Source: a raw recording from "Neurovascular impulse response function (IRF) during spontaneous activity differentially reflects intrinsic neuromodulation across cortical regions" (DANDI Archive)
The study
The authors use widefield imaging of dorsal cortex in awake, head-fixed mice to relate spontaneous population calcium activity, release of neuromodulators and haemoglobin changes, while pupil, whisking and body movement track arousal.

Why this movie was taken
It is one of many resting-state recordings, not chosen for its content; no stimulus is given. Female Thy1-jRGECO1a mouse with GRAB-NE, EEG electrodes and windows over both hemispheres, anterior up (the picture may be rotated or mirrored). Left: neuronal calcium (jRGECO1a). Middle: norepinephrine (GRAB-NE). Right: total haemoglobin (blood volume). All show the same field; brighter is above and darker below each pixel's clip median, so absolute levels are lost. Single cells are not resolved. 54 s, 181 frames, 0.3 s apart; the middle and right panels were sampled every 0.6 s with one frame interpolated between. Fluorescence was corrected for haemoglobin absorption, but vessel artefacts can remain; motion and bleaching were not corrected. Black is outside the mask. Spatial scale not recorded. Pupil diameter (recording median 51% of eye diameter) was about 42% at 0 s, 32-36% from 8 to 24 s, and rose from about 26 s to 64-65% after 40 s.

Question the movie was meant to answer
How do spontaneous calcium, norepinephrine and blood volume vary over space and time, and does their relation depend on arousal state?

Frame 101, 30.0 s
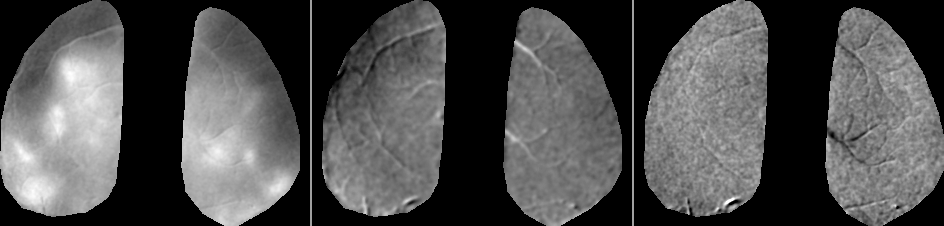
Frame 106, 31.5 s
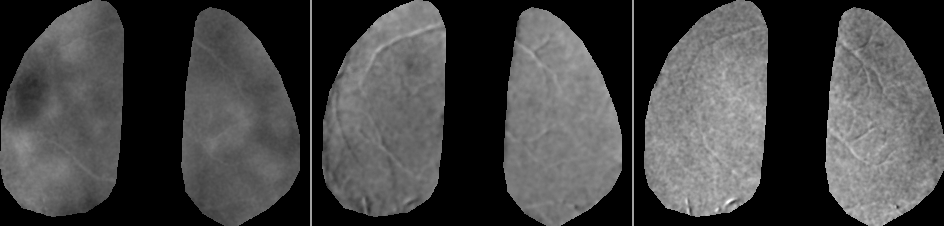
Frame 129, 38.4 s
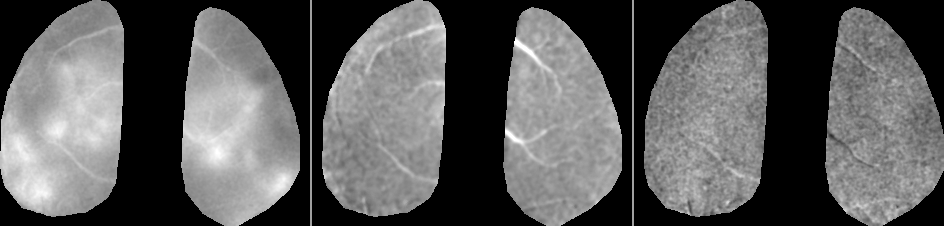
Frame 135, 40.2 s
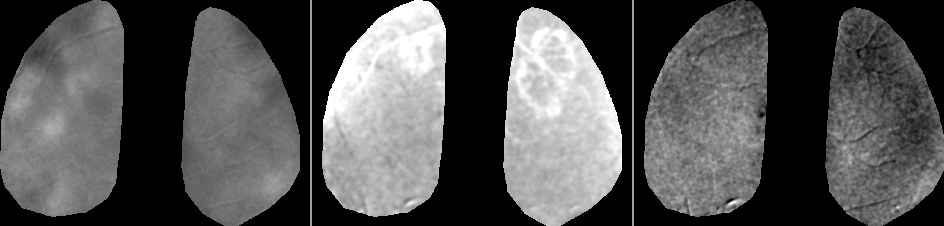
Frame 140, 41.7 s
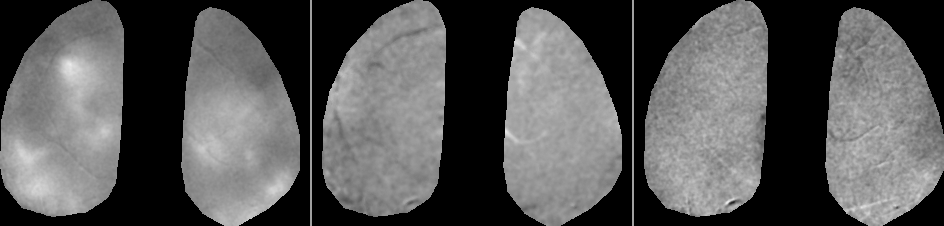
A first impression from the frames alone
Broad bursts of the dilating and wide-pupil state reuse a fixed set of compact hot spots. Seen: the bursts at 30.0, 38.4, 41.4-41.7 and 53.4-54.0 s are not uniform. A central spot recurs at 30.0, 35.4, 38.4, 40.2 and 54.0 s; a posterolateral streak recurs at 30.0, 36.9, 38.4, 41.4-41.7 and 53.4-54.0 s; an anterior-central spot recurs at 30.0 and 41.4-41.7 s. The central spot outlasts its burst at 40.2 s and the streak is active while neighbours are quiet at 36.9 and 44.7 s. The narrow-pupil lateral bursts are larger, smoother domes. Inference: rising arousal may change activity from spreading territories to a fixed network of small nodes, such as higher visual or association areas sharing thalamic drive. Uneven sensor expression or windows between vessels could also fix the spots.

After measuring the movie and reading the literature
Broad cortical bursts replay a fixed patchy map
In one resting mouse, all five brain-wide bursts of activity during and after pupil widening lit up largely the same small cortical patches, but the same patch pattern also appeared five times while the pupil was small, so it is a standing pattern that the bursts recruit and not one made by arousal.

Two tests went against the first reader's claim. The patch map is not special to a wide pupil: a template from the same mouse's other recording finds it in five narrow-pupil events (8 of 87 frames, best r = 0.53, null maximum 0.38). Between bursts it is not commoner when the pupil is wide (0 of 35 wide frames against 8 of 86 narrow). One decisive test, dividing by baseline fluorescence, could not be run because no baseline image is given.

What holds is the fixed map itself. As the pupil widens from 30 s, calcium rises across both hemispheres in five bursts, and all five are brightest in largely the same places: pairwise correlations are 0.68-0.86 with the burst mean removed, against at most 0.42 for shifted maps. The independent template matches 5 of 5 bursts (0.58-0.74). Four patches recur in 5 of 5 bursts and two in 4 of 5; the "central" spot does so in only 3 of 5 and is not a hot spot in the other recording.

The map is not made by the processing that could be checked. Removing a constant map, as median subtraction might add, changes nothing. Vessels, GRAB and haemoglobin do not match it. Saturation flattens some frames, but unsaturated early bursts predict the later ones. Sampling every third frame could hide the order of activation but would not fix positions.

Activity also does not become finer-grained. Fine-scale power falls slightly; the relative change is loss of the large lateral domes, none of which, of three measured, carries the map.

Uneven sensor expression is the main rival. Against it, the map occurs with almost no global rise, and the narrow-epoch gain map does not resemble it (0.08). For it, local contrast rises with local signal at 9 of 9 spots, and the gain maps of the two states are partly shared. It remains a possible contributor.

The scope is one mouse in two recordings. Of two other mice, one has a recurrent map of its own (3 of 3 burst pairs, without marked dilation) and one largely does not (1 of 3). Area names, thalamic drive and a causal role of arousal are untested.

The nearest paper opened, PMC10592480, reports stable resting topographies in this kind of mouse and arousal-dependent patterns; PMC10174627 reports individual domains stable across recordings. What is left is a modest new case: broad bursts replaying one such map, which also flickers at small pupil. The source paper was readable only as an abstract, which does not mention it.

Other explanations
1. Fixed gain from uneven jRGECO1a expression or baseline fluorescence (about 17% as whole cause, likelier as contributor). FOR: fixed positions; contrast grows with burst size; positive slope at 9 of 9 spots; gain maps partly shared between epochs. AGAINST: map at near-zero global signal; 0 of 3 domes carry it; patch weights vary among bursts. Decisive test, dividing by baseline fluorescence, could not be run (no baseline image).
2. First reader's switch from spreading territories to small nodes with arousal (about 5%). FOR: domes fade, bursts appear. AGAINST: five narrow-pupil occurrences; 0 of 35 wide non-burst frames; no rise in fine power.
3. Vessel, motion or haemoglobin residue (about 3%). FOR: vessels visible in calcium. AGAINST: checks.
4. Stereotyped movement pattern (contributor, untested). Movement is raised at 36-42 s and 52-54 s but ordinary at 30.0 and 34.8 s; only 2 s means are given.

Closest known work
Nearest: PMC10592480 (opened; Shahsavarani 2023): awake Thy1-jRGECO1a widefield with pupil; clustering of resting activity gives reproducible symmetric functional topographies (92 ROIs), and correlation patterns shift with arousal. Same: stable small territories and arousal dependence. Left as new: individual broad bursts replaying one patch map that also occurs faintly at small pupil; not described in the passages read.
PMC10174627 (opened): about 115 ICA domains per hemisphere, highly similar between recordings of an animal. Differs: not linked to bursts or pupil.
PMC10015011 (opened): more local, fewer hemisphere-scale voltage waves on waking. Differs: voltage, anaesthesia to wake, no fixed patches.
PMC6181368 (opened): expression in Thy1-jRGECO1a lines differs by region and layer; background for the expression rival.
PMC11177117 (opened): four-channel instrument with a similar preparation; not reported in the passages read.
PMC12611781 (tried, not in the open collection): lead only.

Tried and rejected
Vessel/motion origin: no match. Offset from clip-median subtraction: no effect. Pure gain: not enough alone, not excluded. Finer scale at wide pupil: no. Pupil-exclusive map: rejected in both recordings of this mouse. More frequent map between bursts at wide pupil: rejected, 0 of 35. Coupling change: mostly a range effect. Rhythm: marginal, not claimed. Shared map across mice: not tested. A check failed on a syntax error and gave no data.

